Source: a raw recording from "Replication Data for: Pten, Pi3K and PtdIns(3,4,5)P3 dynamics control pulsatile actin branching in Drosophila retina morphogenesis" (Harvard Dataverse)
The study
The authors examine how Pten, Pi3K and the membrane lipid PtdIns(3,4,5)P3 relate to actin in the developing Drosophila retina. The collection includes movies of wild-type control eyes and of pten mutant eyes carrying the same F-actin reporter.

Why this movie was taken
It is one of several recordings of eyes mutant for the pten3 allele, made for analysis alongside wild-type controls; it was not chosen for what it shows and may be uneventful. Grey is Utrophin::GFP, expressed with a Sqh promoter, which reports F-actin. Single panel, 60 frames, 1 min apart, from 0 to 59 min. Scale 0.085 µm per pixel; 1192 × 1192 pixels, so the field is about 101 µm wide. No stimulus or treatment during filming is stated; developmental age is not given. Each frame was made in ZEN Blue with Z-stack alignment, Gauss filtering and orthogonal projection, so depth is collapsed and fine detail smoothed. One linear contrast was applied throughout; brightness can be compared within this movie but not with other movies.

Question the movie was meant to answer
In a pten mutant retina, where is F-actin found, and how, if at all, do its distribution and level and the cell outlines change over one hour?

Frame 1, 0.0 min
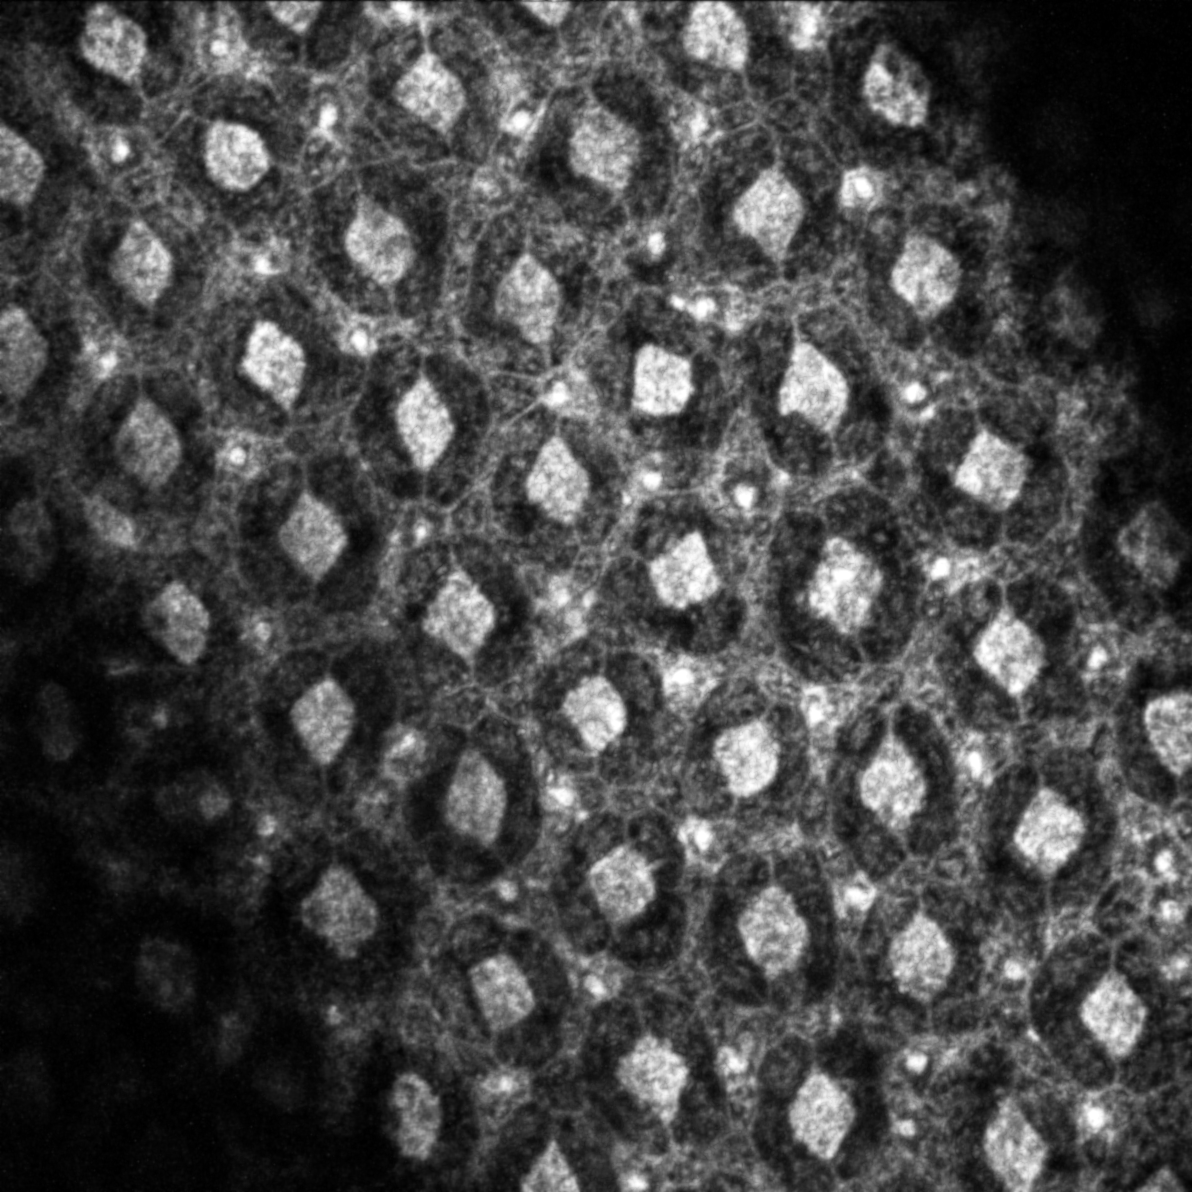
This is a *Drosophila* retina seen from its apical surface. In each ommatidium, four cone cells form the centre and two primary pigment cells enclose them. Secondary and tertiary pigment cells and bristle groups form the lattice between units. In wild-type pupal retinas, adhesion and actomyosin tension shape these cells, and lattice contacts can contract and expand over minutes. Pten converts PtdIns(3,4,5)P3 back to PtdIns(4,5)P2, so its loss should let the Pi3K product build up, possibly shifting the balance between protrusive and contractile actin. The movie asks where F-actin lies, and whether it changes, in this state.

At the start, the mutant epithelium already has its main cell types in place. Utrophin::GFP is strongest and fairly even across the diamond-shaped cone-cell groups, suggesting a dense apical actin meshwork. The surrounding primary pigment cells are poor in F-actin; fine lines at the poles of many diamonds probably mark where the two primaries meet. Lattice cells carry an intermediate meshwork with filamentous strands, and compact bright spots among them are probably bristle groups. Cone-group shape varies, from pointed to nearly square, and the lattice looks uneven, but without a control here neither can be assigned to Pten loss. The dim margins probably reflect eye curvature rather than less actin.

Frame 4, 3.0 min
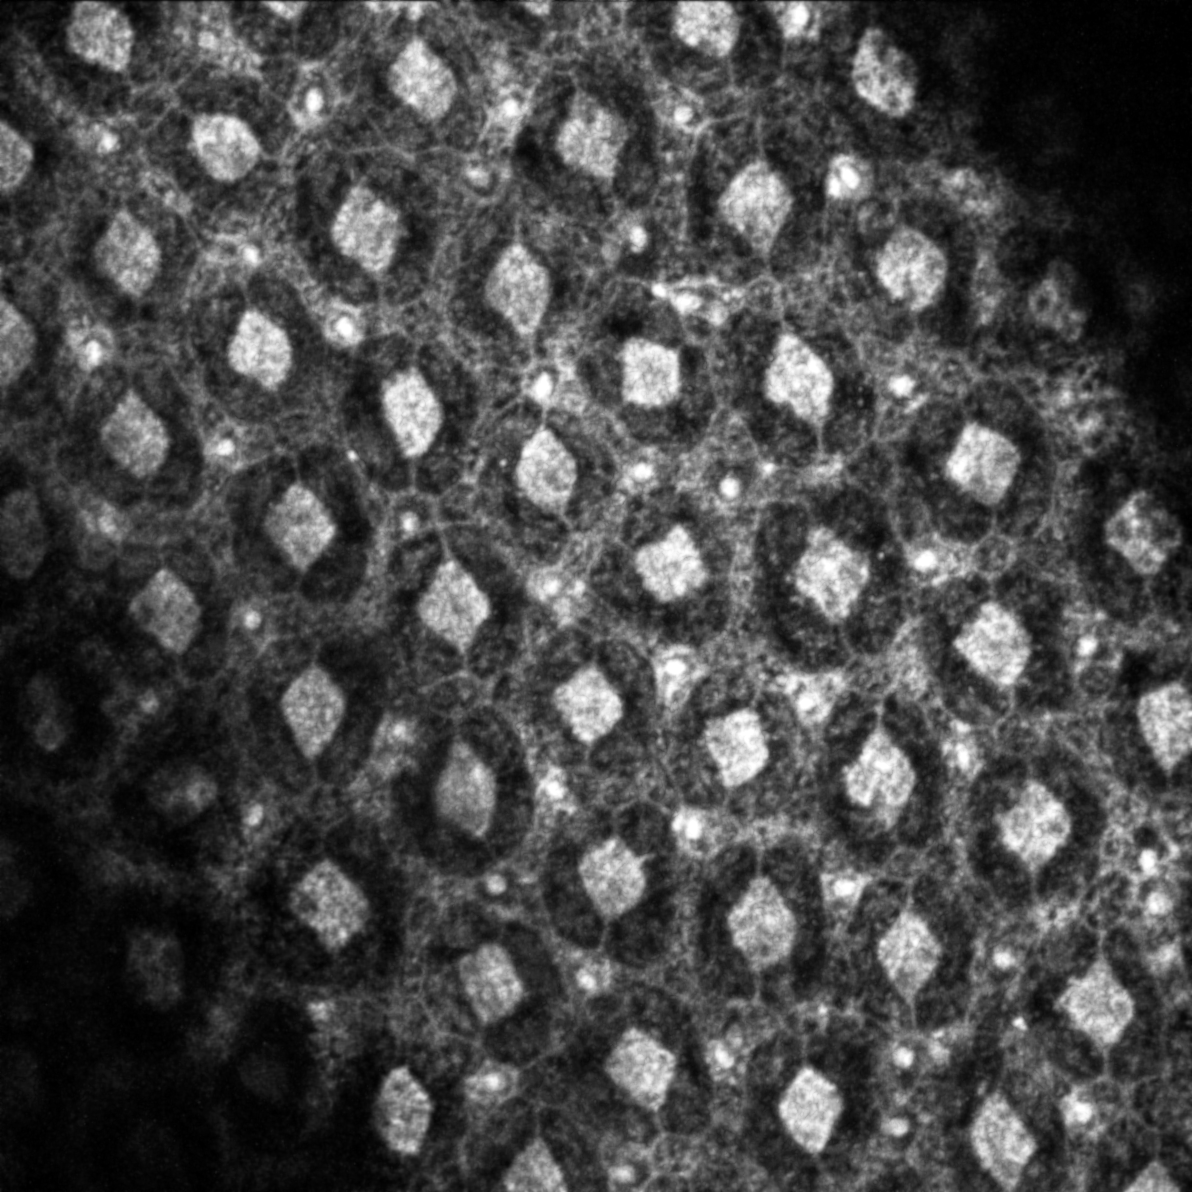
The epithelium keeps its architecture while the apical actin network remodels within it. Cone-cell groups remain rich in F-actin and primary pigment cells poor, with no clear tissue-wide change in level. The slight common shift of all ommatidia is drift, not cells rearranging.

The clearest local changes are where cone cells meet the primaries. One group near the centre, initially skewed with a point at only one pole, gains a sharp opposite corner joined to a thin line by 2 min and keeps it at 3 min. A nearby group goes the other way, its long tip shortening until the group looks squarer. Probably actomyosin and adhesion pull these corners out and let them relax, each ommatidium on its own schedule, though a change in the depth contributing to the projection could also expose or hide a tip.

Several lattice strands prominent at the start have become a finer mesh, consistent with rapid filament turnover. Three minutes cannot show whether these changes cycle or depend on Pten loss.

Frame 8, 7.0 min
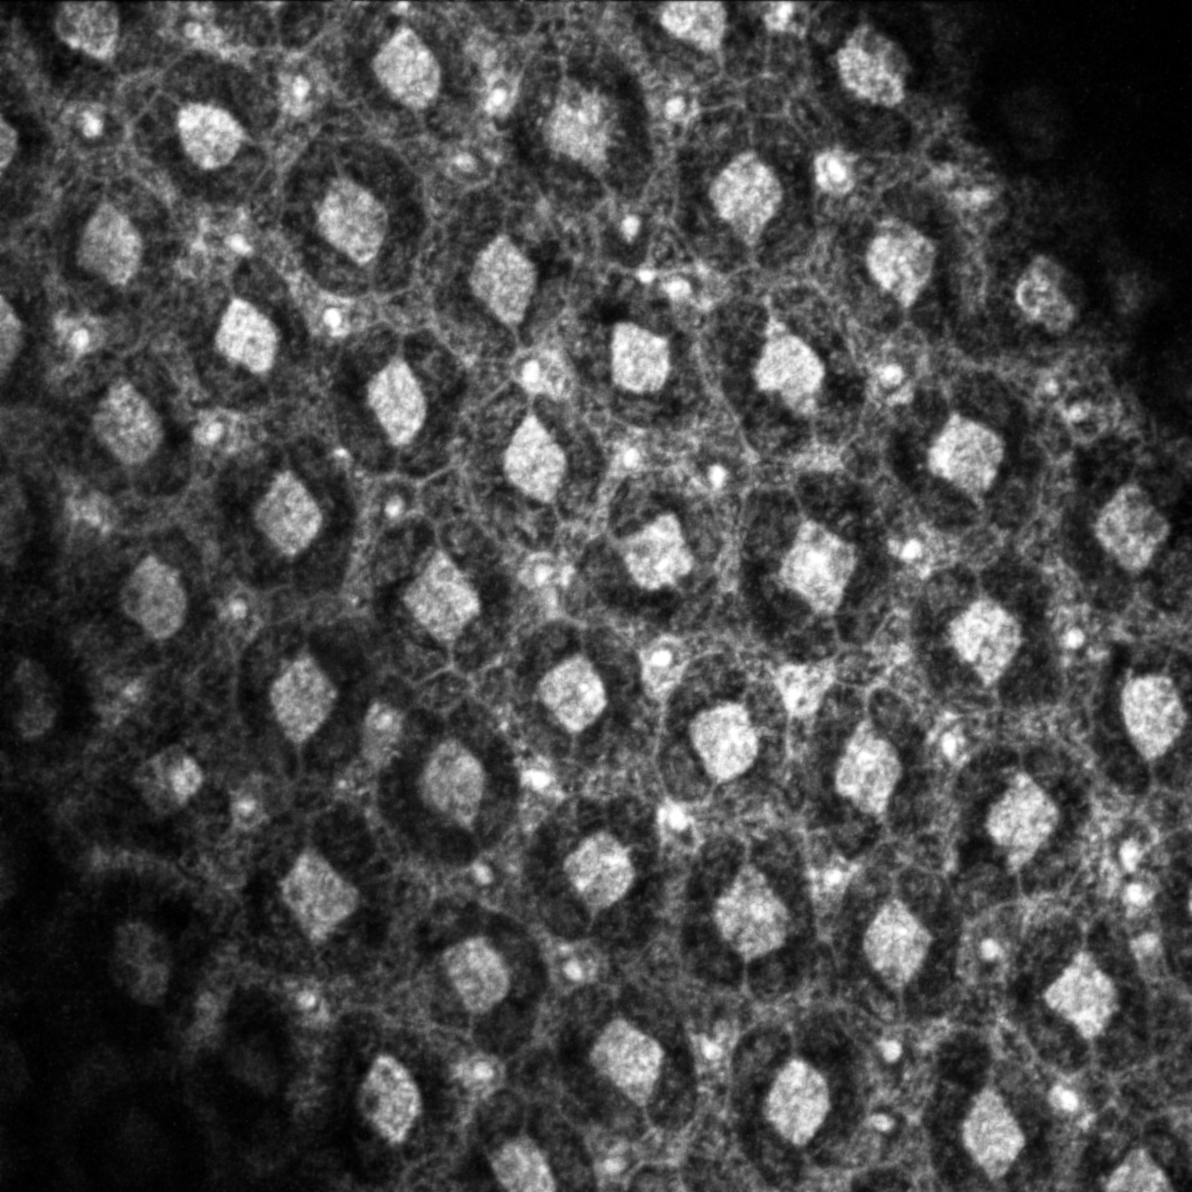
The mutant epithelium keeps remodelling locally without a tissue-wide change in F-actin level or cell arrangement. In the ommatidium just above and beside the centre, the cone group begins with a sharp lower point joined to a thin line. Its upper pole then draws out into a narrow tip by 6 min, while the lower pole blunts by 7 min. This opposite behaviour at two poles of one group suggests that each cone-primary junction is pulled and released separately, probably by local actomyosin. It also makes a simple focus shift a weaker explanation. A neighbouring group becomes more concave-sided, with prominent corners, whereas another below it rounds up.

In the lattice, an elongated F-actin-rich band collapses to compact spots by 5 min. Around one probable bristle group, below the large ommatidium right of centre, lattice cells hold a dense triangular F-actin patch of about 17 to 20 µm². Its strands rearrange from minute to minute, but its extent and intensity stay nearly constant, so assembly and turnover there seem roughly balanced. Without a myosin or membrane marker, contraction and actin turnover cannot be separated, nor can Pten loss be shown to cause these changes.

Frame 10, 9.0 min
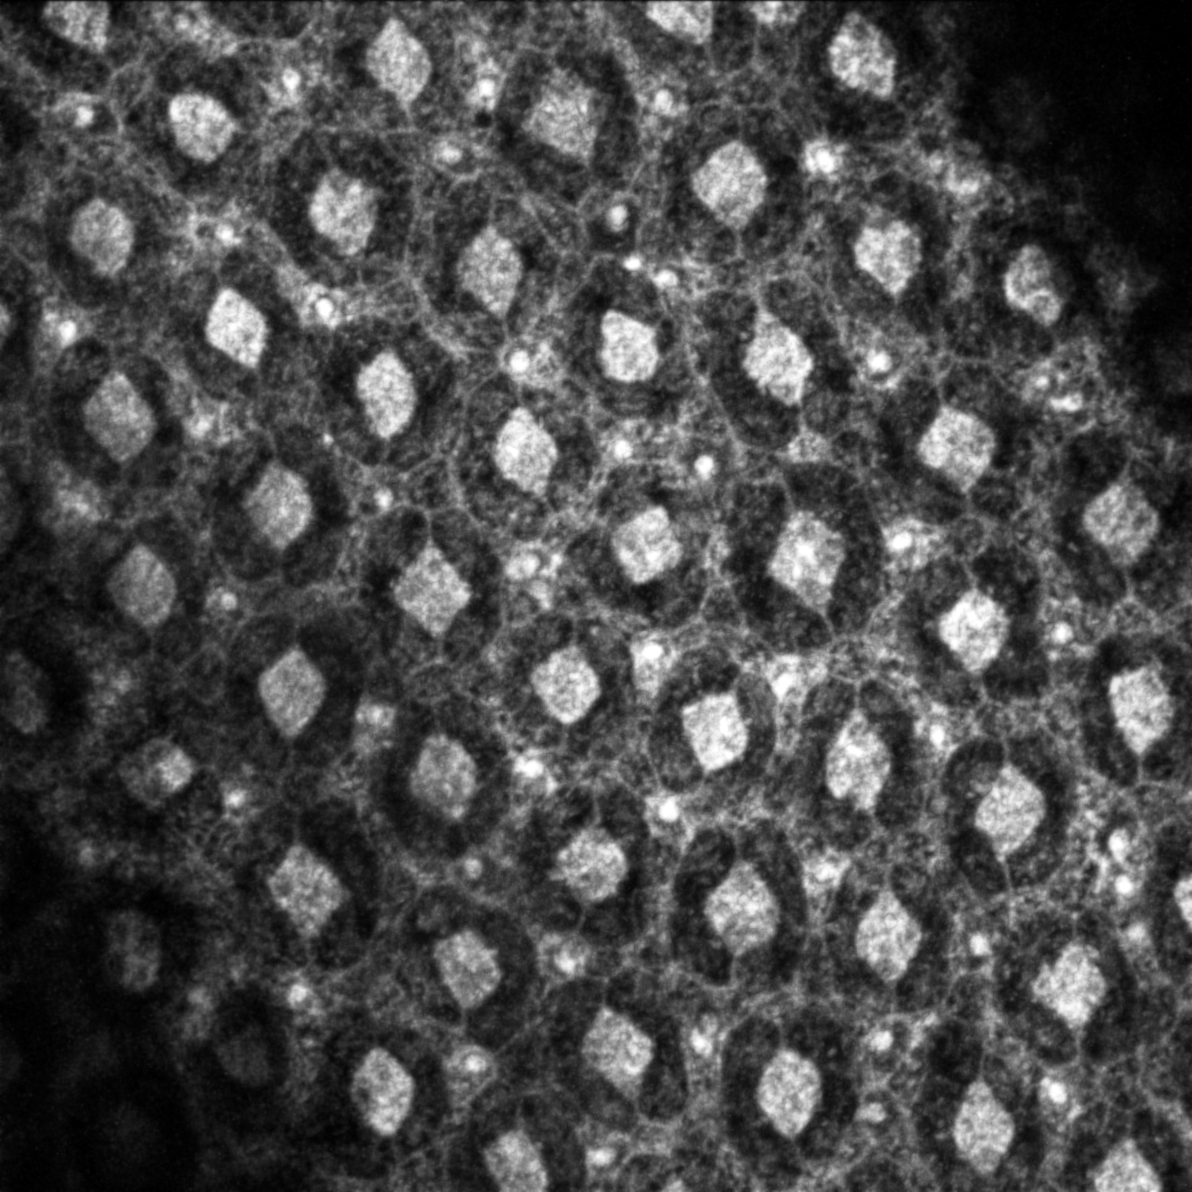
Several cone-cell groups now reverse the shape changes seen just before, the first sign that cone-primary contacts alternate between extension and relaxation. In the ommatidium just above and beside the centre, the cone group loses its drawn-out upper tip by 9 min while its lower pole sharpens again. The concave-sided neighbour fills out into a blunter block, and the group below that had rounded up regains straight sides and corners. Probably tension at each junction rises and falls over a few minutes, but one reversal does not establish a regular rhythm.

Lattice F-actin also shifts locally. The triangular patch at one probable bristle group looks more stranded at 9 min but keeps its extent and brightness, so its filaments are being rearranged rather than lost. Two ommatidial rows up, a broader band of lattice mesh gathers into a small triangular patch, probably a lattice cell contracting its apex or assembling actin there. Cone groups remain F-actin-rich and primaries poor.

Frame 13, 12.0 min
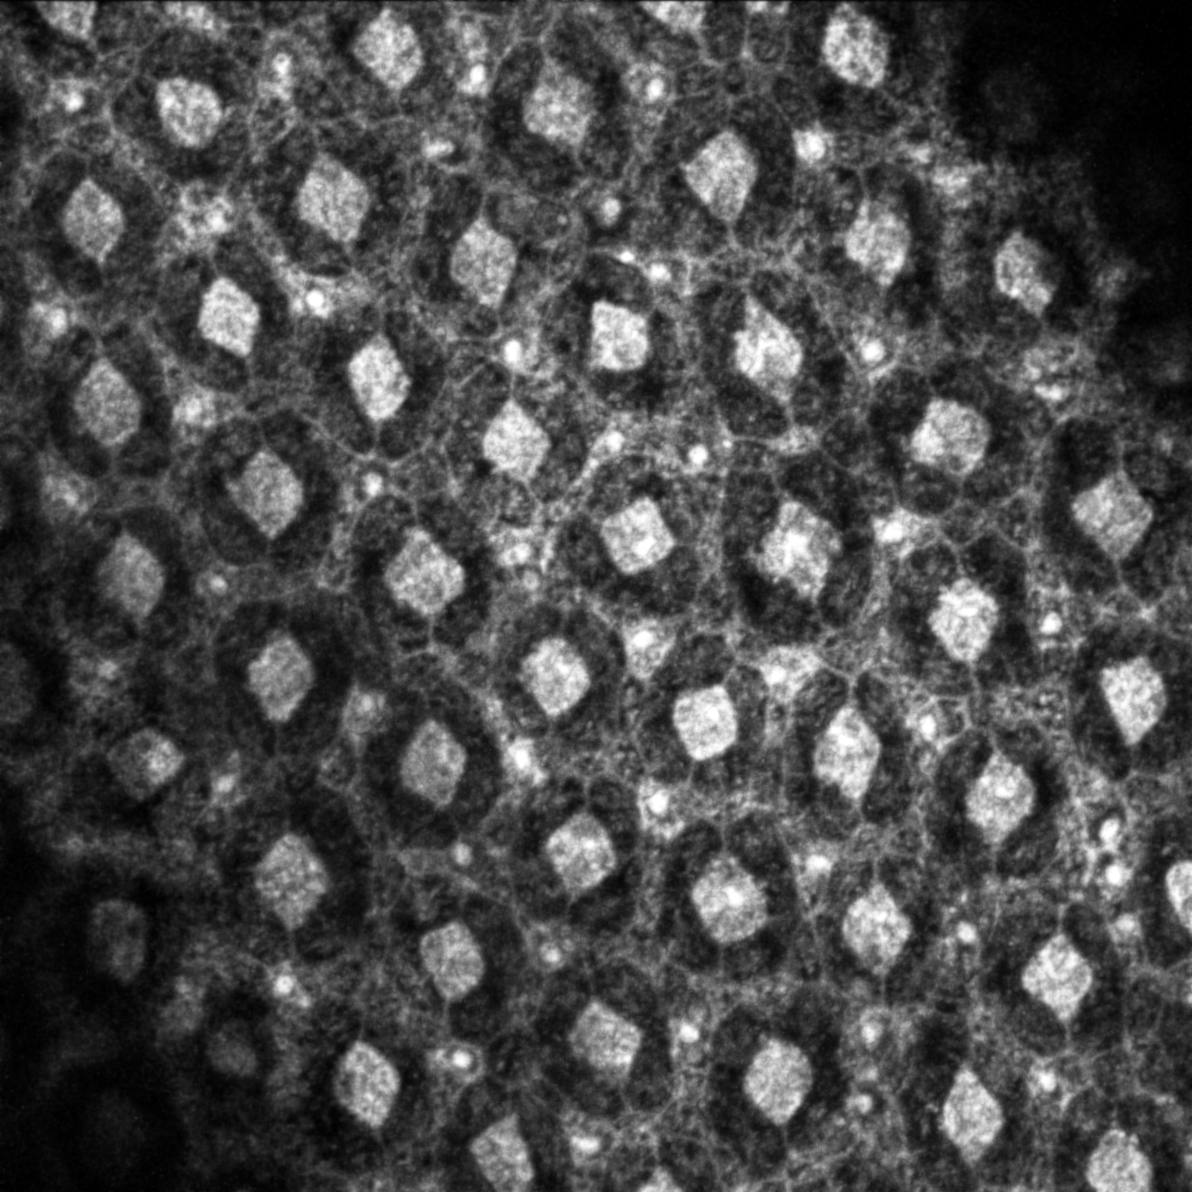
Cone-primary contacts keep alternating between extension and relaxation. Below and to the right of the centre, a blunt cone group draws into a narrow diamond with both poles pointed by 11 min, then shortens and broadens by 12 min. Elsewhere, rounded groups sharpen while a near-square one rounds its corners. This lack of synchrony fits locally controlled tension rather than a tissue-wide pull.

The probable bristle group below the large ommatidium keeps its F-actin-rich triangle. The patch dips by roughly a tenth at 10 min and is back at its former extent by 11 to 12 min, too small a change to count as a new episode of assembly or contraction. The small patch two rows up has faded.

The large ommatidium's cone group has a bright central F-actin focus that stands out slightly more than before, perhaps local assembly near the cone-cell contacts. Cell arrangement is unchanged, and Pten dependence cannot be judged without the control.

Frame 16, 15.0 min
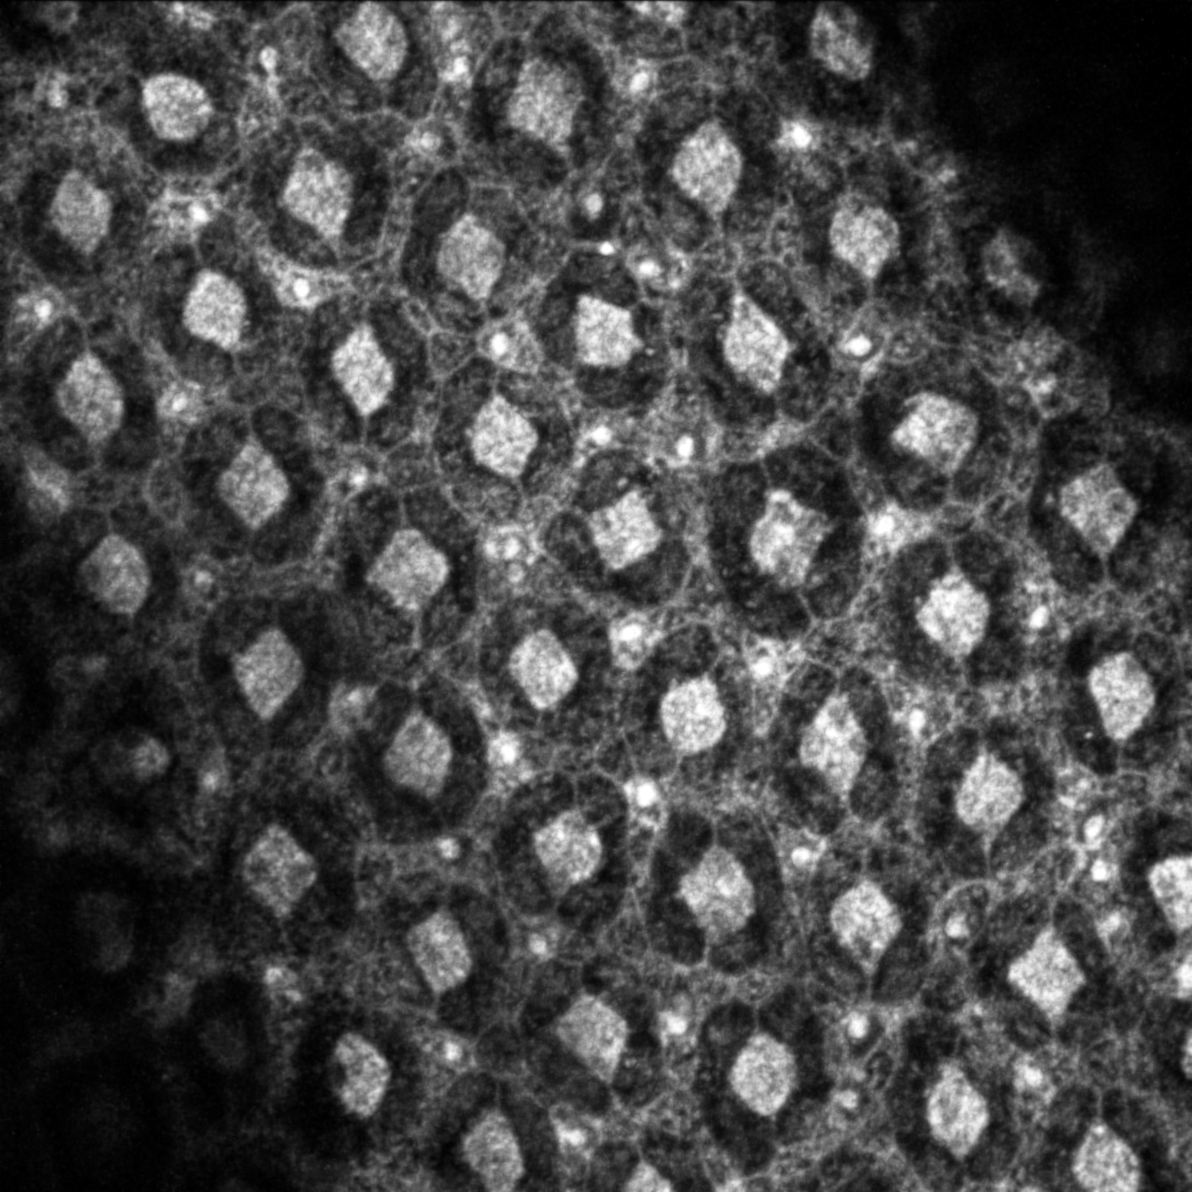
F-actin is being redistributed inside single cells and cone groups while the main accumulations persist. The probable bristle group below the large ommatidium shows a more compact core with strands by 15 min, yet its patch shrinks only by about a tenth. In the large cone group right of centre, the bright focus is off-centre by 15 min, at the blunt upper pole, and one flank is concave. Filament turnover and redistribution by contraction could both contribute. All F-actin signal drops about 7% in the single step from 13 to 14 min, most strongly at the curved margins, so a focus shift may account for part of both changes.

Cone-primary contacts keep changing independently. The group below and to the right of the large one sharpens into a diamond by 14 min, then rounds up by 15 min. Two groups above gain a point on one side, so lateral corners are remodelled too, probably where cone-cone junctions meet a primary cell. Another square group rounds off. Cell arrangement holds.

